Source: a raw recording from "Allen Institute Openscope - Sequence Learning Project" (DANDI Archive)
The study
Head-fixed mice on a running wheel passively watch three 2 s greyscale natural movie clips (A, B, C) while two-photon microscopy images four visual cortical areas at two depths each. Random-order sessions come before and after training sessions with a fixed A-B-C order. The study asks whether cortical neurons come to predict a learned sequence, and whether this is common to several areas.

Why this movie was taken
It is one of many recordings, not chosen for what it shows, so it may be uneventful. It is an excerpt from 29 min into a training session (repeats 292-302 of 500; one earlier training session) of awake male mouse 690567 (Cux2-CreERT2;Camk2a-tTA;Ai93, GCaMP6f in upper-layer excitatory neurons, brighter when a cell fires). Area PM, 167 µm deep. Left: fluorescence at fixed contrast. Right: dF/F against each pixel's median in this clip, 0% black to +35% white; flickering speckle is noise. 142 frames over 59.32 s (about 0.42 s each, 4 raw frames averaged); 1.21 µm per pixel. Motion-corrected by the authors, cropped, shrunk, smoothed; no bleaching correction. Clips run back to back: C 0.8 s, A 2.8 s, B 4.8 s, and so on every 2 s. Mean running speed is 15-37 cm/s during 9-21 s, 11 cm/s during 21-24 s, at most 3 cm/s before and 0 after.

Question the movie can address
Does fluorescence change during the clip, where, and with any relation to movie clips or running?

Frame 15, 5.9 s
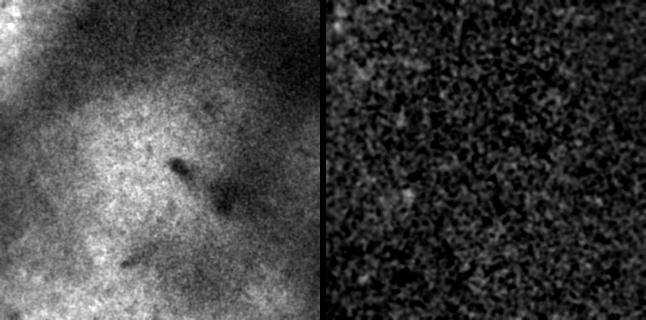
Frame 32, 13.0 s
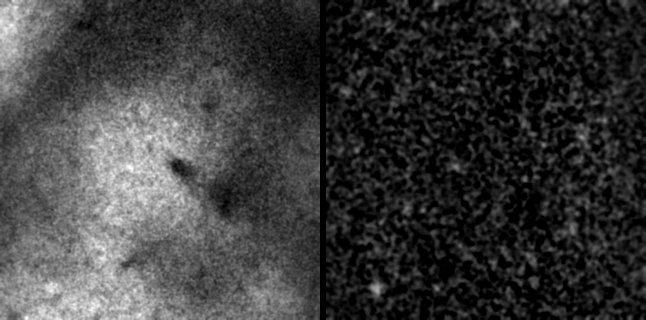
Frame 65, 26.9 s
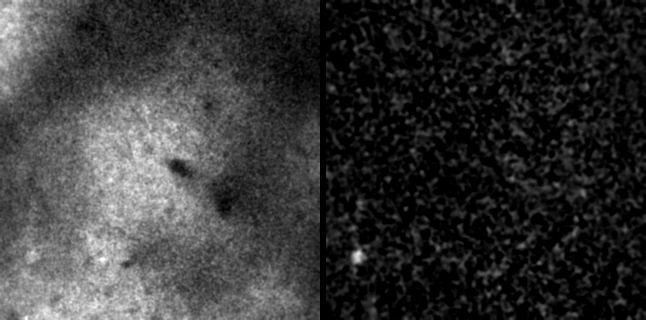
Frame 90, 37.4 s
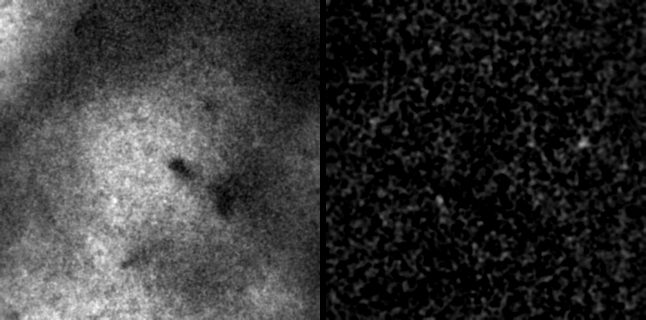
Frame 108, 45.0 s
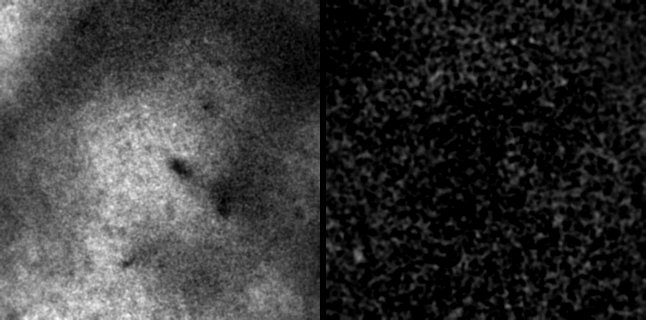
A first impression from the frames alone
A second corner cell marks late A, just before the A-to-B change, drops out after the run and returns once. Seen: the lower kymograph row is lit at about 4.6, 10.5, 16.4-16.8 and 22.7 s, at or just before the B onsets at 4.8, 10.8, 16.8 and 22.8 s. It then shows nothing clear at the next four changes and returns weakly at about 52.6 s, again just before B (52.8 s). It is also lit near late C (faint at about 14 s, clearer at 20.2 s). At 10.5 s the diffuse screen-linked signal was at its lowest, so B's light was probably not yet up. Inference: late-A images or expectation of B could drive it. Its first event came with the mouse nearly still and the last at rest, so running is not required, yet it skipped four changes after the run. The notes and summary do not describe this cell's locking.

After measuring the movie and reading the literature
One cell fires near the end of clip A
On three recording days one small cell in a mouse's higher visual cortex lit up clearly near the end of the same movie clip on 15 of 27 showings and never near the end of the other clips or grey, which looks like an irregular response to that clip rather than to the clip that follows.

What could not be tested comes first: there is no recording of this cell before training, so a learned expectation of B cannot be fully separated from a response to clip A itself.

A small source in a corner of area PM lights up near the end of clip A. In the main movie it rises 16-27% at 4.6, 10.5, 16.4-16.8, 22.7 and 52.6 s, against 2.3% noise, peaking 1.6-1.9 s into A. It is separate from the brighter cell above and fires when that cell is quiet, though the two correlate at 0.45 in this movie. Motion is a quarter of a pixel or less, and averaging four raw frames can blur onset but not choose clip A.

The same field was filmed on two later days. With one threshold, the source responds on 5 of 10, 7 of 10 and 3 of 7 showings of A: 15 of 27 in all, against 0 of 63 for everything else, even when the window closes before the next clip starts. The A preference is clear, but nearly half the A trials fail.

In random order, the five A trials not followed by B all exceed every non-A trial (p = 1e-5), and grey or C before B gives nothing (three trials). As a group, then, A suffices without B. Trial by trial the evidence is thinner: only one of the five passes the threshold, against two of two when B follows. That difference is not significant (p 0.19) but cannot be dismissed with seven trials.

Two details of the first reading change. The flash in C at 20.2 s comes from a neighbouring footprint. The drop after the run is real in this excerpt (four of four strong, then one of six, p about 0.04, chosen post hoc), but whether those trials are weak or silent is unsettled. Running is not required: 7 of 10 trials at rest respond the next day, and only 3 of 7 during steady running.

The best account is a visual response to something near the end of A, with variable gain (about 85%, inferred; clip images were not available). Response size shows no detectable trend over sessions (p 0.83), and an untrained mouse in another area has sources responding only late in a clip; both are weak support.

The dataset record shows no single cells. Sparse movie episodes stable in time and unstable in gain are known from V1 (PMC8397750), and pre-transition activity can precede training (PMC10849505). What is left is one more example, in PM.

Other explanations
1. Learned expectation of B evoked by A: about 10%. For: starts before B; random order came after training, and such an expectation would also appear in A-not-B trials; the two A-then-B trials are the only ones besides one A-then-C to reach z 3. Against: no growth across sessions, still present after half an hour of random order, late-clip responses in an untrained mouse.

2. Spill-over from the bright neighbour: under 2%. Separate footprint, fires with the neighbour quiet; uncorrelated in the other two movies, though 0.45 in the main one.

3. Motion, focus or screen light: under 1%.

4. Chance timing: under 1%. The footprint was fixed in the main movie and tested in two others.

5. Running or arousal gain: open. For: strong responses in the main movie cluster around the one run (p 0.038-0.048, post hoc). Against a strict rule: first and last events at about rest, 7 of 10 trials at rest the next day, only 3 of 7 during steady fast running. Slow gain drift fits as well.

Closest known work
PMC8397750 (nearest; passages read): mouse V1 L2/3 responses to repeated natural movies are sparse episodes, stable in time and unstable in gain over weeks. Same: a brief fixed-latency response with varying gain. Differs: V1, weeks, populations; here PM, days, one cell. Nothing new in kind is left: only another area and a random-order check of one cell.

PMC10849505 (passages read): V1 L2/3 in sequence training; raised activity at an omitted element, and ramping before the next sequence already present before training. Same: activity before a transition need not be learned. Differs: V1, ABCD sequences.

PMC13496207 (abstract only): ramping under passive stimulation present in naive animals, attributed to intrinsic timing. Different stimuli.

PMC10619982 (abstract only): movie-fields, firing in specific movie segments. Electrophysiology, one silent movie.

PMC9020820 (abstract only): behavioural state affects dLGN movie responses; bears on the gain rival only.

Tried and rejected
Could processing have made it? Averaging four raw frames (0.42 s) blurs onset but cannot create A-specific timing; dF/F against the clip median and fixed contrast were avoided by measuring the left panel with a local ring; motion correction leaves sub-pixel shifts. The 59 s excerpt limits counts to 10 A cycles and can make the post-run drop look special.

One disk for the whole lower row mixes sources, so I unmixed three templates.
My earlier word 'reliably' was dropped: 12 of 27 A trials fail z 3.
Weak post-run trials as true responses: trace says yes, averaged picture shows none; left open.
Population scan: peak-picked ROIs, unequal counts, no formal multiple-test correction; used only to show that late-only responses exist untrained.
The two movies of the other trained mice were not opened because they cannot contain this cell.

